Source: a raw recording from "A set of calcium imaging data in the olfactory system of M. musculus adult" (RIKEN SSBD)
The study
In vivo two-photon GCaMP imaging at several levels of the adult mouse olfactory system, comparing activity during nasal airflow (natural breathing, artificial sniffing or continuous flow) and during odors at several dilutions. Narrow strips were scanned fast to follow single sniff cycles.

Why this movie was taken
It is one odor trial of many. A living, tracheotomized mouse expresses GCaMP3 (brighter when calcium rises) in mitral/tufted cells, probably imaged as dendrites in glomeruli (inferred). Odor: acetophenone 1:100 (from the file label) for 12 s; onset about 55 s, so offset about 67 s, is inferred, not recorded. Artificial sniffing, one cycle per 0.6 s (inferred); no sniff trace. Both panels show the same 282 x 24 µm strip. Top: fluorescence, lightly smoothed. Bottom: dF/F against the 48-53 s mean, blurred 4 µm, offset not subtracted; black no change, red +30%, yellow +80%, white +150% or more, blue -25%, cyan -50%. 292 frames, 0.096 s apart, each the mean of 3 scans, cover 48.0-75.9 s of 81 s. Motion and bleaching are uncorrected.

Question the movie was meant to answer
Does fluorescence change around the odor period, where in the strip, in which direction, and is any change timed to the sniff cycle?

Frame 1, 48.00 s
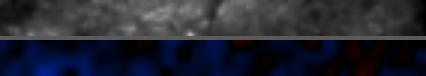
The strip probably crosses the glomerular layer of the olfactory bulb, where mitral and tufted cells spread their apical tufts to collect input from olfactory sensory neurons. Each glomerulus receives axons from neurons sharing one odorant receptor, so an odor normally excites some glomeruli and leaves others silent or inhibited through periglomerular and short-axon cell circuits. Airflow alone can also drive this input, because many sensory neurons respond to mechanical pressure; with the trachea bypassed, artificial sniffing sets that rhythm. GCaMP3 reports the resulting calcium entry, but it is slow enough to blunt each 0.6 s cycle. The experiment will ask whether acetophenone adds to, replaces or suppresses this airflow-driven activity, and in which tufts.

Now, about 7 s before the inferred odor onset, the mitral/tufted processes are at rest or in ordinary sniff-driven activity. Resting fluorescence fills a mottled neuropil, split by a narrow dark cleft that may be a glomerular border or a small vessel. Calcium signal sits slightly below the baseline mean over much of the strip and slightly above it in a few patches, mostly on the far side of the cleft from the brightest neuropil. These small differences could be sniff phase, shot noise or slight brain movement; one frame cannot separate them.

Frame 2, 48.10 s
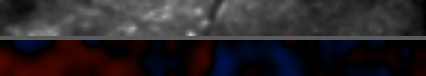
The mitral/tufted processes on the broad side of the cleft, including the bright neuropil, move from slightly below their baseline mean to slightly above it in one 0.1 s step, well before the inferred odor onset. The rise is well under 30%. Beyond the cleft, the tufts stay near or just below baseline, and the patches that were raised before have faded. A sniff-driven burst of receptor-neuron input could produce this, since glomeruli differ in airflow sensitivity and phase, and GCaMP3 can begin to rise this fast.

However, the tissue itself has probably shifted: the bright puncta sharpen, and the cleft looks narrower and crisper, with a weak gain on one flank and a loss on the other. A small displacement in or out of focus could explain much of the change. Only repetition at about 0.6 s, without matching movement, would support a sniff rhythm, so this is not yet a neural event.

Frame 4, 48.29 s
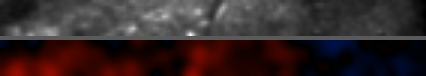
The mitral/tufted processes on the broad side of the cleft gain more calcium signal and then level off, while those just beyond the cleft rise about 0.1 s later. The first group peaks near 48.19 s, still under 30% above baseline, and has eased slightly in places by 48.29 s. Over that last step, the neuropil next to the cleft on its far side moves from just below baseline to just above it, and the most distant tufts stay slightly low.

This staggered order is what sniff-driven input would probably look like if neighbouring glomeruli receive airflow-evoked receptor-neuron drive at different phases or strengths. It cannot be an odor response, because onset is inferred to be nearly 7 s away. The cleft changes shape briefly but looks much as it did at 48.10 s, while the signal remains raised, so sideways movement alone is a weaker explanation than before. A focus shift is still possible, and one rise does not establish a rhythm.

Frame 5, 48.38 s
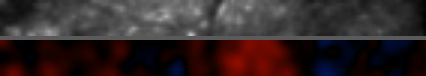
The tufts just beyond the cleft now carry the strongest calcium signal, while those on the broad side fall back toward baseline. The raised neuropil forms a compact domain about 45 µm wide, plausible for a strip cut through a mouse glomerulus (median effective diameter about 78 µm in 8-week mice, PMC12686850), and averages about 11% above baseline, 15–18% in places. The farthest tufts stay slightly low, so the rise is not a uniform brightening of the strip.

If this is neural, one glomerulus is probably receiving airflow-driven input about 0.2 s after its neighbours, as other studies find for glomeruli with different sniff phases. The broad side is less convincing: it loses about half of its remaining gain within 0.1 s and dips below baseline in spots beside the cleft. That is on the fast side for GCaMP3, whose fluorescence decays over about 0.2 s in beating heart cells (PMC4630588). The cleft and its bright flank also blur in the same step, so a focus shift probably contributes, and I would weaken my earlier case against movement. The next cycle, near 49.0 s, will test the rhythm.

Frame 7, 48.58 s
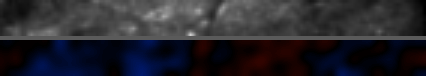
The mitral/tufted processes are returning to a low-calcium state, with the tufts just beyond the cleft the last to fall. Their signal drops in two steps from about 11% above baseline to about 3%, while the broad side is at or below baseline by 48.48 s and stays low. If airflow drives this, receptor-neuron input has probably paused between sniffs and calcium is being cleared. The dip need not mean inhibition, because the baseline averages peaks and troughs of any sniff rhythm.

The pattern now resembles that at 48.00 s, about one presumed cycle ago, as a sniff rhythm would predict, but one return is not proof. Losing about two thirds of the gain in 0.2 s is near the limit for GCaMP3, whose signal decays over about 0.2 s in beating heart cells (PMC4630588), so calcium clearance could just account for it, though movement may still contribute. The bright neuropil sharpens again without regaining signal, so focus alone does not explain its level. A repeat should raise the broad side near 48.8 s, then the tufts beyond the cleft near 49.0 s.

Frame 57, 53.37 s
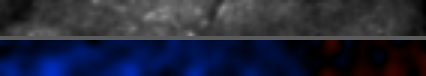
The mitral/tufted processes pass through a small calcium cycle about every 0.60 s all through these five seconds, with no sustained change in state up to about 1.6 s before the inferred odor onset. The cycles are only about ±5% of baseline. In each one the broad side peaks first and the tufts beyond the cleft follow 0.1–0.2 s later. In a recent one, the broad side barely passes baseline near 52.99 s, the tufts beyond the cleft peak at about 4% around 53.18 s, and by 53.37 s both are low.

A steady period and order repeated over eight cycles strengthen the case for airflow-driven input reaching neighbouring glomeruli at different phases, though without a sniff trace it remains an inference. Movement is not excluded, least of all on the broad side: its puncta sharpen and soften nearly in step with its signal, and brain motion could follow the same ventilation rhythm. The tufts beyond the cleft lag that sharpening, so a focus shift explains them less well.

The farthest tufts, at baseline or slightly low at the start, are now slightly raised and join the later rise. Slow drift in focus or weak changes in input could explain that; odor should not.

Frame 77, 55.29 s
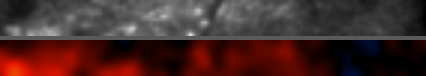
The mitral/tufted processes on both sides of the cleft show a larger, more synchronous calcium rise about 0.3 s after the inferred odor onset, possibly the first acetophenone-driven input. In one 0.1 s step the broad side goes from near or below baseline to roughly 20–30% above it in patches, and to about 40% at its end far from the cleft. The tufts just beyond the cleft rise to about 11% in the same step, while the farthest stay near baseline.

The cycles leading up to this kept the broad-side-first order. In one of them, near 54.33 s, the tufts beyond the cleft reached about 16%, their largest swing so far, which shows how strongly they can fluctuate before odor. In the last cycle the broad side peaked near 54.81 s and the beyond-cleft rise was barely 1%, so the later member varies greatly in strength although its timing holds. The new rise begins about 0.6 s after the last one, so odor is probably adding to sniff-timed receptor-neuron input. Puncta sharpen again, but they were similarly sharp at 54.81 s with less gain, so focus is unlikely to explain everything. The next cycles must show whether this persists.

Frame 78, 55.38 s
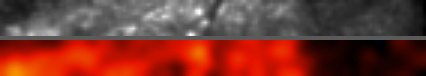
The mitral/tufted processes are now probably receiving their first strong acetophenone-driven input, because calcium on both sides of the cleft climbs for a second step, beyond anything in the earlier airflow-like cycles. Most of the broad side and the tufts just beyond the cleft reach roughly 25–45% above baseline, and the end of the broad side far from the cleft reaches perhaps 60%. Neuropil beside the cleft that had barely changed at 55.29 s joins in, although one small patch there lags.

The rise stops abruptly about 60 µm beyond the cleft, and the farthest tufts only return to about baseline. That edge matches the compact domain seen at 48.38 s and probably marks a glomerular border, with a weakly tuned neighbour outside it. The puncta and cleft hold their positions while the gain roughly doubles in places, so movement is now a poor main explanation. One strong sniff-length rise still cannot show whether the odor response will persist or follow each cycle.

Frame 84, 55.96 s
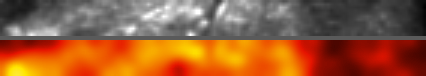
The mitral/tufted processes now show an odor-period response that builds across sniffs. By 55.57 s calcium averages about 35–50% above baseline on the broad side and about 55% in the tufts just beyond the cleft. The broad side then falls back to roughly 25–35% by 55.77 s, still well above its earlier level, and surges again to about 45–55% by 55.96 s, with its hottest patches above 75%. The two surges start about 0.6 s apart, so each artificial sniff probably delivers a new burst of receptor-neuron input before GCaMP3 calcium signal from the last has decayed. The tufts just beyond the cleft hold their gain about 0.1 s longer and dip only to about 46%.

The farthest tufts do respond, correcting my suggestion that they might be only weakly tuned: they reach about 24% on average at 55.67–55.77 s, then ease as their neighbours surge again. That opposite timing argues against light spilling over from the stronger glomerulus and suggests slower or later input. Puncta largely hold position, so movement explains little. One small patch beside the cleft stays comparatively low.

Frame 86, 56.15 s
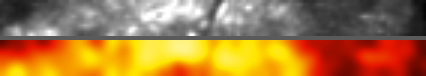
The mitral/tufted processes are building on the second odor-period surge, probably because receptor-neuron input from this sniff adds to calcium signal left by the first. The bright neuropil beside the cleft now leads, averaging about 85% above baseline and reaching 110–120% at its hottest; most of its gain comes by 56.05 s, and it then nears a plateau. The tufts just beyond the cleft climb through both steps to about 77%, with spots near 100%. The end of the broad side far from the cleft, strongest at 55.38 s, has levelled off, so inputs within the strip differ in how they build.

The farthest tufts rise mainly in the last step, to about 30–40% in one patch. Their earlier peak also trailed the broad side's, so the lag has now recurred, supporting later input or slower recruitment rather than light spread, especially since weaker neuropil separates them from the strong domain. Their smaller gain may be partly understated, because unsubtracted offset shrinks dF/F most in dim tissue.

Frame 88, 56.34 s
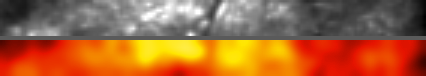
The mitral/tufted processes are probably entering the gap between sniff-driven bursts, and their calcium signal subsides in the order it rose. The broad side falls through both steps: its end far from the cleft drops to about 30% above baseline, while the bright neuropil eases from about 85% to 65%. The tufts just beyond the cleft hold for one step, then decline from about 78% to 66%.

The farthest tufts do the opposite, climbing to about 34% on average and 45% in places, and the weak neuropil before them fills in to around 30%. Their earlier high at 55.67–55.77 s came about 0.6 s before, so a delayed response to each sniff is now better supported. With that gap filled, separation no longer argues against light spread, but rising while the stronger domain falls still does.

The broad side loses about a third of its gain in 0.2 s, which GCaMP3 can follow when input stops, since its signal decays over about 0.2 s in beating heart cells (PMC4630588). Its far puncta also soften, so a focus shift may exaggerate the fall a little.

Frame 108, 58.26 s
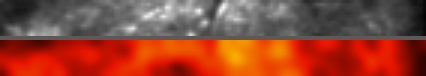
The mitral/tufted processes have passed their peak and settled into a smaller, sniff-modulated response about 3 s after the inferred odor onset. The glomerulus beyond the cleft built up longest: it peaked one sniff after the bright neuropil, at about 87% above baseline near 56.8 s, and has led since then. In the latest cycle the bright neuropil reaches only about 59% at 57.88 s, down from about 84% at 56.15 s, while the tufts just beyond the cleft still reach about 72% at 57.88–57.97 s. Every sniff since the peak has produced a burst, spaced near 0.6 s, which supports sniff-timed input.

The loss is uneven, so bleaching is an unlikely cause. Receptor neurons feeding the broad side may be adapting, or periglomerular inhibition may be curbing their release, while the glomerulus beyond the cleft sustains its drive. Between bursts the broad side falls to about 25–35% and the beyond-cleft tufts to about 50%, still well above the pre-odor level. The far puncta soften briefly at 58.07 s but are crisp again by 58.26 s with the signal still low, so movement does not account for the trough.

The farthest tufts climbed to about 41% near 56.9 s, again after their neighbours, but since about 57.3 s their peaks fall with the broad side's. The delayed response I proposed therefore lasted only the first three sniffs.

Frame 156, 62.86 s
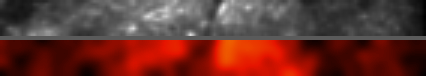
The mitral/tufted processes adapt in two stages, well before the inferred odor offset. The broad side goes first: its cycle average falls to about 20–30% above baseline by 59.8 s, while the glomerulus beyond the cleft still peaks at about 75%. That glomerulus then loses its sustained calcium too. Its low points fall from about 50% at 58.26 s to about 15% at 62.38–62.48 s, where the broad side is similarly low. The next burst still lifts it to about 41% by 62.67–62.76 s, so the swing of each sniff stays near 25% while the level beneath it drops by two thirds. That peak comes about eight 0.6 s periods after the one near 57.9 s, supporting sniff timing.

Receptor-neuron adaptation or presynaptic inhibition could remove a steady component of drive and let calcium clear between sniffs; falling odor concentration is another possibility, though the different timing in neighbouring domains argues against it as the only cause. In other work, longer odor exposure weakened glomerular responses mainly by adaptation in the periphery (PMC4585128), whereas repeated odor pulses reduced mitral/tufted output while receptor-terminal input held steadier (PMC8474650). By 62.86 s the glomerulus beyond the cleft remains strongest, the bright neuropil averages about 20%, and the outer tufts on both sides are mostly below 15%. Brief softening at 62.38 s suggests movement still exaggerates that trough.

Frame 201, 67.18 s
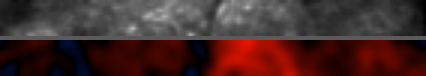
The mitral/tufted processes hold two different states to the end of the inferred odor period: the glomerulus beyond the cleft stays driven, while the broad side has sunk nearly to its airflow-like range. Since about 62–63 s the beyond-cleft tufts have stopped declining. Most of their bursts peak at about 35–45% above baseline and fall to about 13–23% between sniffs; the latest runs from about 22% at 66.70 s to 44% at 66.98 s and back to about 20% by 67.18 s. The broad side peaks only near 14%, about 0.1–0.2 s earlier, and dips slightly below baseline in patches between sniffs. The farthest tufts keep a gain of about 10–20% with a clear sniff rhythm.

Because one domain holds its response, falling odor concentration or general bleaching cannot easily explain the broad side's loss; glomerulus-specific adaptation or inhibition is likelier. The plateau also means that adaptation beyond the cleft was largely complete by about 62 s and left a stable, sniff-locked drive.

The latest fall matches ordinary post-sniff decay and softer puncta, so it is not evidence of odor offset; the next bursts will test that.

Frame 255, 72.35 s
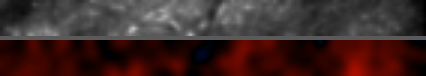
The mitral/tufted processes beyond the cleft and on the broad side have returned to an airflow-like state about 5 s after the inferred odor offset, but the farthest tufts have not. The beyond-cleft glomerulus gave its last odor-period burst near 67 s. Its next two bursts reached only 18% and 15%, and its cycle average was near baseline by 69 s, so acetophenone probably cleared from the nasal cavity within a sniff or two. Occasional later swings, such as about 20% near 71.78 s falling to about 3% by 72.06 s, resemble the largest one before odor. The broad side cycles within about ±8% throughout and rises again from 72.06 to 72.26 s.

The farthest tufts instead gain signal as their neighbours lose theirs. From about 15% at the offset they climb to 20–27% between 69 and 71.5 s, as a compact domain, then fall to about 8–11% by 72.06–72.35 s. A similar post-odor elevation with slow waves appears in three repeat trials of this strip, so it is not a chance event. Release from inhibition, or a slow offset response, could produce it; mitral/tufted cells that fire to decreases in odor are known (PMC6397952). A slight plane shift did occur, because a fine process in the bright neuropil stays about 20% brighter than before odor, but that process does not follow the slow wave, so drift alone explains it poorly. Tissue or blood-flow changes remain possible.

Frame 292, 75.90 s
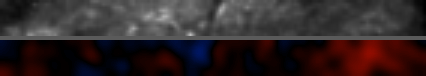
The mitral/tufted processes of the two odor-adapted domains keep cycling around their pre-odor level, about 9 s after the inferred offset, and the whole strip sinks a little at the end. The tufts beyond the cleft still gave bursts of up to about 16% near 74.08 s, so what remains there is fluctuating airflow-like activity rather than leftover odor-period calcium. In the last two cycles they stay near or below baseline, reach about -7% at 75.61 s, and recover to about baseline by 75.80–75.90 s. The broad side does the same, lowest at its far puncta, then returns near baseline within 0.2 s. Those puncta soften and sharpen in step, so movement may cause much of this last swing. Bleaching is unlikely: at 74 s all domains still averaged at or above baseline, and the drop comes within a second or so.

The farthest tufts remain raised but keep wandering slowly. They rise from about 8% to 23% near 73 s, reach about 24% at 74.56 s, then fall to about 10–11% by 75.90 s. Steady focus drift would not reverse like this, so slow local changes in calcium, movement or blood flow are likelier, and the movie cannot separate them.

Overall, acetophenone probably raised sniff-timed activity throughout the strip, with adaptation strongest on the broad side, the response beyond the cleft lasting longest, and the farthest tufts left raised afterwards.

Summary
Mitral and tufted cells spread their apical tufts in glomeruli, where receptor-neuron input excites them and local circuits shape the response. Before odor, their GCaMP3 signal cycled every 0.60 s by about ±5%. The broad side peaked first and the tufts beyond the cleft 0.1–0.2 s later in every cycle, though the later peak varied in strength, up to about 16% at 54.33 s. From 55.29 s calcium rose on both sides and built over two bursts. The bright neuropil peaked at about 84% on average (110–120% at its hottest) at 56.15 s, and the glomerulus beyond the cleft at about 87% near 56.8 s. The farthest tufts rose later and less, to about 41%. The broad side then faded steadily, while the beyond-cleft glomerulus held until about 59.8 s and settled into a pulsing plateau from about 62 s. At 66.98 s it still reached 44%, against about 14% on the broad side. It fell near baseline by 68–69 s, so the odor drive there probably ended promptly. The farthest tufts rose again after offset, to 20–27% at 69–71.5 s, and stayed raised and wandering to the end.

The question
The movie answers it partly. Fluorescence clearly increases during the inferred odor period, from 55.29 s to about 67–68 s. It rises across nearly the whole strip: strongest in the bright neuropil and just beyond the cleft, weakest in the farthest tufts. No odor-period suppression appears; the small dips below baseline also occur before odor. Odor-period bursts repeat every 0.60 s, the same period as before odor, so odor adds to a rhythm that already exists. Three repeat trials show the same increase, period and order, with onset shifting by up to about 0.6 s. Before odor the broad-side puncta sharpen in step with the signal, so movement may contribute to that small rhythm. In the first seconds of odor the bursts are larger and no longer follow sharpness, which favours neural activity. Without a sniff trace, motion correction or a recorded odor command, phase and exact latency remain unproven.

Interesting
1. Neighbouring domains adapt differently. The broad side nearly loses its response, while beyond the cleft the level between bursts falls from about 50% to 15–20% but each sniff's swing stays near 25%. Tonic and sniff-locked drive may therefore adapt separately. Receptor-specific adaptation, presynaptic inhibition or GCaMP3 summation could contribute. I am fairly confident of the difference, not the cause. Imaging receptor-neuron terminals with GABA-B receptors blocked, and a faster indicator, would separate them.

2. For the first three odor sniffs the farthest tufts peaked after the broad side (55.67, 56.34 and 56.92 s), then came into step from about 57.3 s. Early recruitment could be slower there, through weaker input or lateral circuits. Confidence is low to moderate: few cycles, dim tissue, possible light spread. Sniff-aligned averages over many trials and dilutions would test it.

3. The farthest tufts brightened after the odor ended, as a compact domain that rose and fell over seconds, and the repeat trials show a similar elevation. Release from lateral inhibition or an offset response is possible; so is a local tissue or blood-flow change. Confidence that it happens is good, that it is neural low. Odorless control trials, a calcium-independent reference and longer recording would decide.

